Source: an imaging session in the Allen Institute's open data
# A rare 24-second state in motor cortex, and a task won without clear learning

Seventeen minutes into a brain–computer interface task, 18 nearly silent neurons in a mouse's motor cortex switched on. They stayed active for 24 seconds while the surrounding circuit went quiet, and then they stopped. When the task was over, the same state came back three times, for about as long each time.

The task asked nothing of these cells. It rewarded the activity of one other neuron, and the mouse won 95 of 100 trials. Yet that neuron's activity at rest would have won nearly as many. The session shows layer 2/3 as a collection of cell groups with their own occasions for firing: brief mass surges, an orderly sequence around each drink, and one long, rare state.

## The circuit and the experiment

Excitatory neurons in layer 2/3 of primary motor cortex receive input from sensory cortex, frontal cortex and thalamus. They excite one another and the deeper neurons that send commands to the brainstem and spinal cord. Here 352 of them were imaged 58 times a second, 150 micrometres deep, in a six-month-old male mouse expressing the calcium indicator jGCaMP8s. Activity is given as the percentage rise in fluorescence over a low baseline, so even a quiet cell reads about 7%. A calcium event is a distinct transient, probably a burst of spikes. The neuropil, the mesh of axons and dendrites between cell bodies, also glows and reports the pooled activity of many cells.

One cell, the conditioned neuron, controlled a water spout. Each trial began with the spout withdrawing and a tone sounding. Whenever the cell's fluorescence exceeded a threshold, the spout stepped closer, faster for a brighter signal. If it completed its 13 or so steps within ten seconds, a lick released water. The signal then had to fall below threshold before the next trial could start.

The task lasted 19 minutes, with four minutes of rest before it and nine after. A 20-minute block of optogenetic stimulation, not examined here, ended three minutes before the first rest. The experimenter cut the gain, the spout speed earned per unit of fluorescence, three times, to a fifth of its starting value. Spout steps and licks, sensed as contacts with the spout, were available for this account. Body movement and pupil size were not, so every statement below about posture or arousal is an inference.

## Eighteen quiet cells hold a state

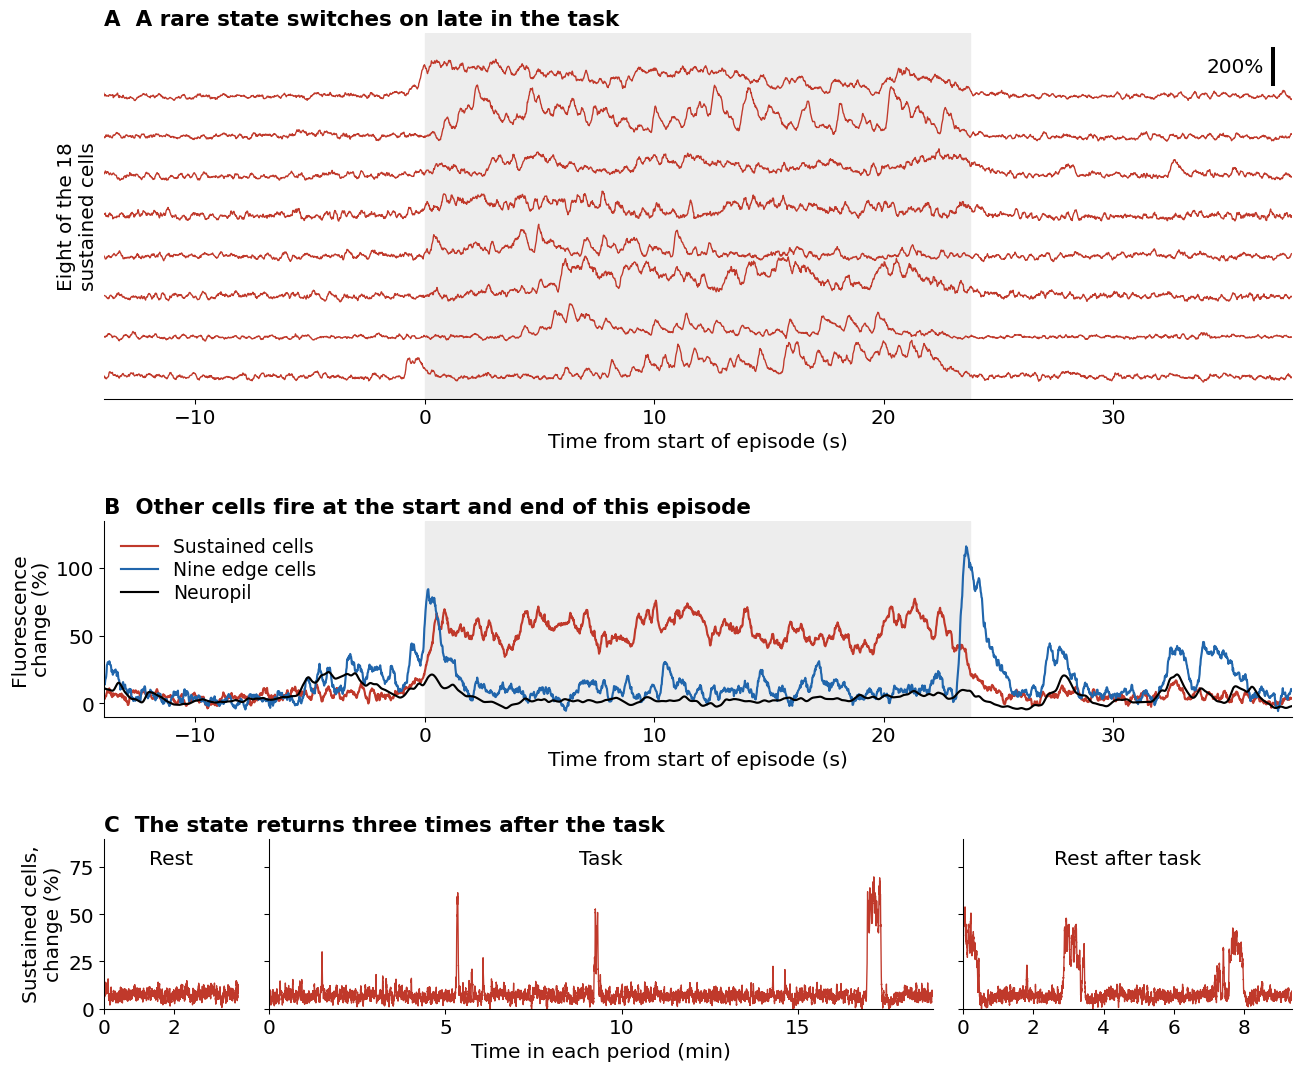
The long episode began three seconds after the reward on trial 93. The 18 sustained cells, 5% of the population, rose from a mean of 7% above baseline to 55%. A typical member went from about one calcium event a minute to 33. Some started at once and others joined several seconds later, but the group's average stayed level. Two start tones came and went without ending the state. The mouse missed the first of those trials and collected water on the second, about two seconds before the state ended.

The rest of the circuit fell quiet. The other cells dropped from 10% to 7% on average, about their level in ordinary lulls. The conditioned neuron produced no events, and the neuropil stayed low. This was a change in which cells were active, with no general rise in activity.

Cells picked for one striking moment could be a coincidence, so the later rest period is the real test. There the group switched on for 27 seconds, for 24 seconds, and for at least 25 seconds in an episode already under way when imaging resumed. Its mean level was 35%. The pattern across all 352 cells matched the task episode with correlations of 0.66 to 0.74, while no other stretch of that rest exceeded 0.26. Membership was partly fluid: nine of the 18 were again strongly active, and seven new cells joined. The state was absent from the short first rest, but it had appeared for three and six seconds earlier in the task, each time just after a drink.

A shift of the brain under the microscope explains this poorly. A shift should dim some cells as it brightens others, and no cell fell more than about 5% below its baseline. The members also produced separate, sharp transients, with a median correlation of only 0.02 between their fast fluctuations. They shared the slow state and kept their own timing.

That independence fits a steady common input better than cells igniting one another in synchronous bursts. My guess is that the input signals a held posture, such as a raised or braced forepaw. Rat motor cortex contains neurons that fire while a lever is held and keep firing when the hold is extended (Saiki and colleagues, 2014). In mice, sensation from the forelimb strongly shapes the membrane potential of motor cortex neurons (Voigt and colleagues, 2026). Here the two most distant of the session's 840 spout contacts both fell inside the episode, as if a paw were in the way. Grooming is another candidate, and its stereotyped bouts might explain the similar durations.

Nine other cells burst at both the start and the end of the task episode. Both moments coincided with spout contacts, however, and these cells burst only weakly at the edges of the rest episodes. They may reflect ordinary licking or movement.

## The circuit does not return to its working state

The long episode marked a turning point. Before it, surges of population activity filled 22% of the task, easing to about 16% in the final five minutes. In the 88 seconds that remained afterwards they filled 4%. The cells that fired during drinking, steady at 33–35% through most of the session, reached only 19% over the five rewards that followed.

Behaviour changed at about the same time. Until then the mouse had licked a median of 0.15 seconds after the spout arrived, and had only once been more than a second late. On three of the last four trials it left the spout waiting for 6.5 to 13 seconds. The spout kept arriving all the same.

My guess is satiety after some 90 rewards. The sustained state may last longer in an animal that has lost interest in water, which would explain why it filled about 13% of the later rest. One transition cannot show whether the state contributed to the disengagement or merely accompanied it.

## Brief surges recruit much of the population

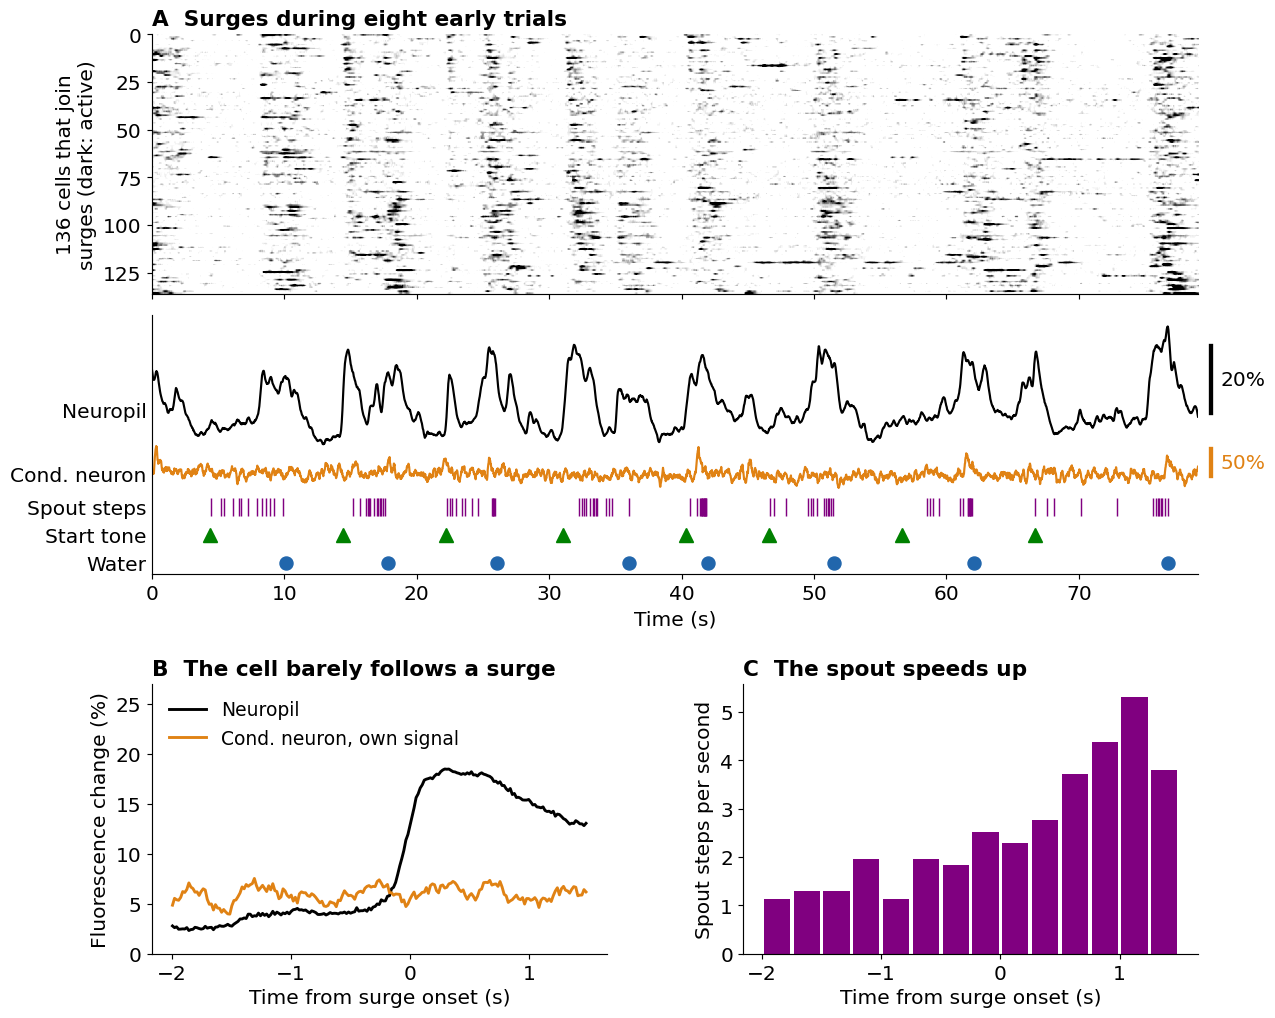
While the mouse was working, the circuit alternated between quiet and surges, defined as moments when the neuropil across the field brightened by more than 12%. There were 169, lasting a median of one second. They took up 20% of the whole task and only 6–7% of either rest period.

In all, 136 cells (39%) increased their activity during surges, counting only those that survive a severe correction for neuropil light. A standard correction gives 247. Only one of the 18 sustained cells was among the 136. Even so, individual cells were mostly independent. The strongest shared pattern, which followed the surges, accounted for 7% of the variance, or 13% once recording noise is set aside.

Trial onset could trigger a surge but did not guarantee one. Thirty-three cells responded promptly to the withdrawing spout and tone, and a full surge followed on 40 of 100 trials. Other surges arose mid-trial, between trials or at rest, so they did not need a moving spout.

Surges probably accompany bouts of movement, such as reaching with the tongue or shifting the forelimbs. Movement signals are widespread in the mouse brain and are stronger in motor regions (Wang and colleagues, 2025). A brief rise in arousal would look similar here.

## Neuropil light helps move the spout

The conditioned neuron took little part in the surges. It produced 8.3 events a minute inside them and 9.7 outside. During the spout's travel the order reversed, 7.5 against 4.2, but on too few events to be sure. Across some 50 surges that began mid-trial, its own signal averaged 6% both before and after onset. Nevertheless the spout sped up from 1.6 to 3.5 steps a second.

The likely explanation is optical. The interface read all the light from the cell's location, including light from the surrounding neuropil. The threshold lay so close to baseline that this control signal exceeded it in 55% of samples. An average surge carried the signal from just below threshold to 8% above. Surges filled 27% of the spout's travel time but contained 61% of its 95 arrivals, although some of those surges were probably reactions to the approaching spout.

A simulated spout driven by the recorded control signal reproduced the real trial durations well (rank correlation 0.92). It scored 94% hits with a median travel time of 3.8 seconds. With the neuropil contribution removed, it scored 78% and took 5.8 seconds. Most of that loss came from dimming the signal against a fixed threshold. With average brightness preserved, it still scored 94% and took 4.3 seconds. Even a signal flattened to its average level, with only fast noise left, won every simulated trial.

Surges therefore influenced when the reward came, while success itself required little more than the usual brightness of the cell and its surroundings. An action that produced a surge could be reinforced by earlier water. That might weaken the pressure to single out the conditioned neuron.

## The conditioned neuron recovers its resting rate

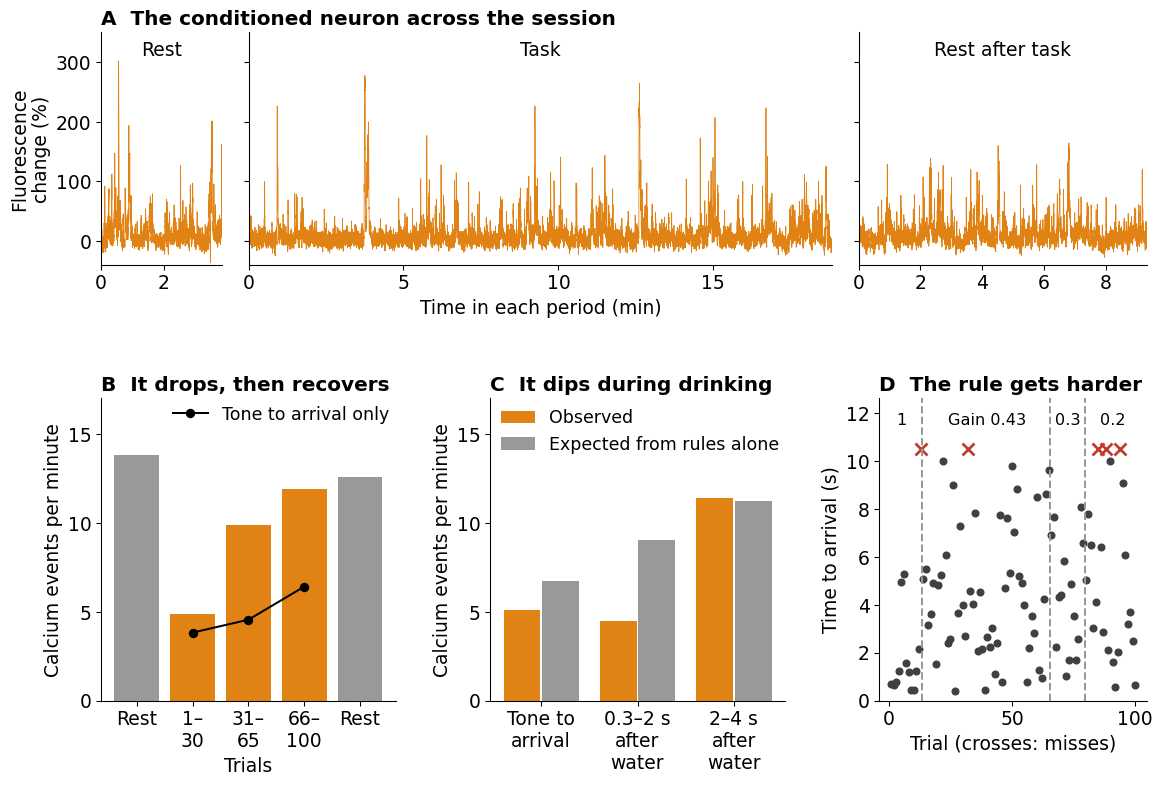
In other work with this task, mice roughly double the conditioned neuron's response within 40 trials, while most neighbours change little (Daie and colleagues, 2026, a preprint). Parts of this session look like that, and the experimenter's note describes it as showing learning. The cell's event rate rose from 4.9 a minute in the first 30 trials to 9.7 in the next 35 and 11.9 in the last 35. Its upward trend during trials ranked fourth among the 352 cells. One of its events accompanied 6 of the first 29 hits and 21 of the last 32. Travel time rose from about one second to four with the first cut in gain, then held there through the last two.

Other observations weigh against learning. The cell, probably chosen for being active, had produced 13.8 events a minute at rest before the task and produced about 12 afterwards. It grew quiet when the task began, and the rise only brought it back. Most of the rise came between trials. From tone to arrival the rate went only from 3.8 to 6.4. Its trend during trials was also modest (rank correlation 0.25), and fell to 0.17 without the last ten trials, when the mouse was disengaging.

Nor did its firing become usefully timed. Activity from the first rest period, played through the same rules, would have scored 91% hits in a median of 2.7 seconds. Activity from the second would have scored 88% in 3.9 seconds. Shifting the task signal in time, so that it bore no relation to the tones, left the score at 94%. With the gain held constant, simulated trials did not get reliably faster across the session.

The cell produced 5.0 events a minute between tone and arrival and 11.1 from two to four seconds after water. The rules create most of that contrast, because a quiet cell prolongs a trial and an active one ends it. Simulated trials run freely over the same activity gave 6.8 and 11.2. The clearest departure was a dip during drinking, to 4.5 events a minute against 9.0 expected.

Firing after the drink postponed the next trial. The typical extra wait stayed near one second, but four late waits lasted 11 to 34 seconds. Daie and colleagues also saw waits lengthen in mice that learned.

A simple reading is that this neuron prefers quiet periods, is held down by inhibition or reduced input while the mouse works and drinks, and is released as effort wanes. Reinforcement of a small and poorly timed increase remains possible. With success almost guaranteed from the first trial, the circuit had few failures to learn from.

## A sequence follows the lick

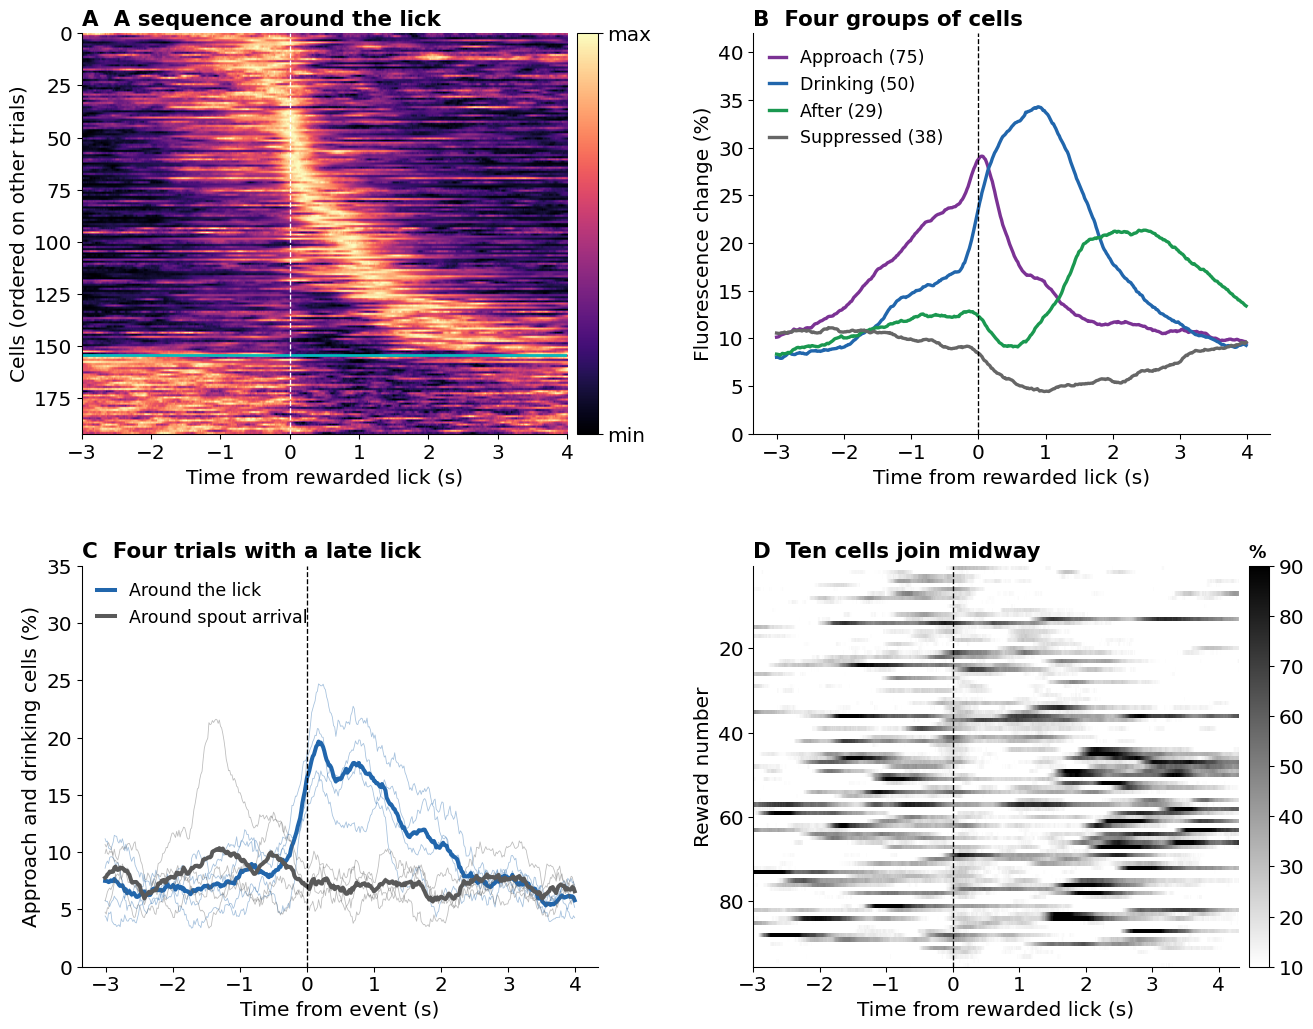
The most dependable pattern surrounded each drink. In all, 154 cells (44%) were reliably activated around the rewarded lick and at least 38 (11%) were suppressed. The activated cells peaked in a repeatable order, with peak times correlating at 0.80 between alternate trials.

The sequence is continuous but can be divided into three parts. Seventy-five approach cells built up over about two seconds, peaked at tongue contact and then fell quickly, although licking continued for another second. Fifty drinking cells peaked at about 0.9 seconds. Twenty-nine cells peaked after licking had usually ended, at about 2.2 seconds. The suppressed cells were lowest a little over a second after the lick.

Four trials in which the mouse licked at least 4.6 seconds late separate the spout's arrival from the action. Arrival alone evoked nothing in the approach and drinking cells. When the mouse finally licked, both groups responded on all four trials, and the later cells followed. The slow build-up was missing from these licks and from licks at a dry spout. Instead, approach cells rose abruptly about 0.2 seconds before contact. The two-second ramp therefore probably reflects anticipatory movements and the surges that help bring the spout in, while the final sharp rise belongs to starting the lick.

Drinking cells reached 33% with water and 18% during 22 bouts of dry licking. Dry bouts were shorter, three licks against eight, so this does not establish a reward signal. Neither the decline of the drinking cells nor the onset of the later cells followed the last spout contact from trial to trial (rank correlations near 0.1), although the mouth may have kept moving unseen. The sequence may mirror a stereotyped chain of reaching, drinking, swallowing and settling, with local inhibition quieting the cells that are not involved.

## Ten cells add a step midway

One of the sharpest changes in the session involved cells that had no control over reward. A group of ten burst together after only 5 of the first 43 rewards. From trial 46 it burst after seven rewards in a row, and after 20 of 24 in all, typically peaking 2.4 seconds after the lick. It then eased to 10 of the last 28. The jump was just as clear when the cells were chosen on half the rewards and judged on the others.

No rule changed near trial 46. The cells had not drifted into focus either, because their baseline brightness changed by only 2% and they had produced similarly large bursts earlier. Their activity was unrelated to that of the conditioned neuron. They were already coupled during the first rest, with a median pairwise correlation of 0.17, against 0.03 for random sets of lick-related cells.

An existing group thus acquired a regular slot in the trial. My guess is that the mouse picked up a small habit, such as repositioning a paw after drinking. If so, neurons can change their apparent task tuning from one trial to the next without any new wiring among them.

## What this session adds

In this one mouse, a cell's activity depended heavily on which state the circuit was in. Cells that looked almost silent for a quarter of an hour fired vigorously once their state arrived, so some of the familiar sparseness of layer 2/3 may reflect how few behaviours an experiment samples. The same dependence on state complicates learning. A rewarded neuron more than doubled its event rate and the mouse almost always succeeded, yet that rate only climbed back to what the neuron did at rest.

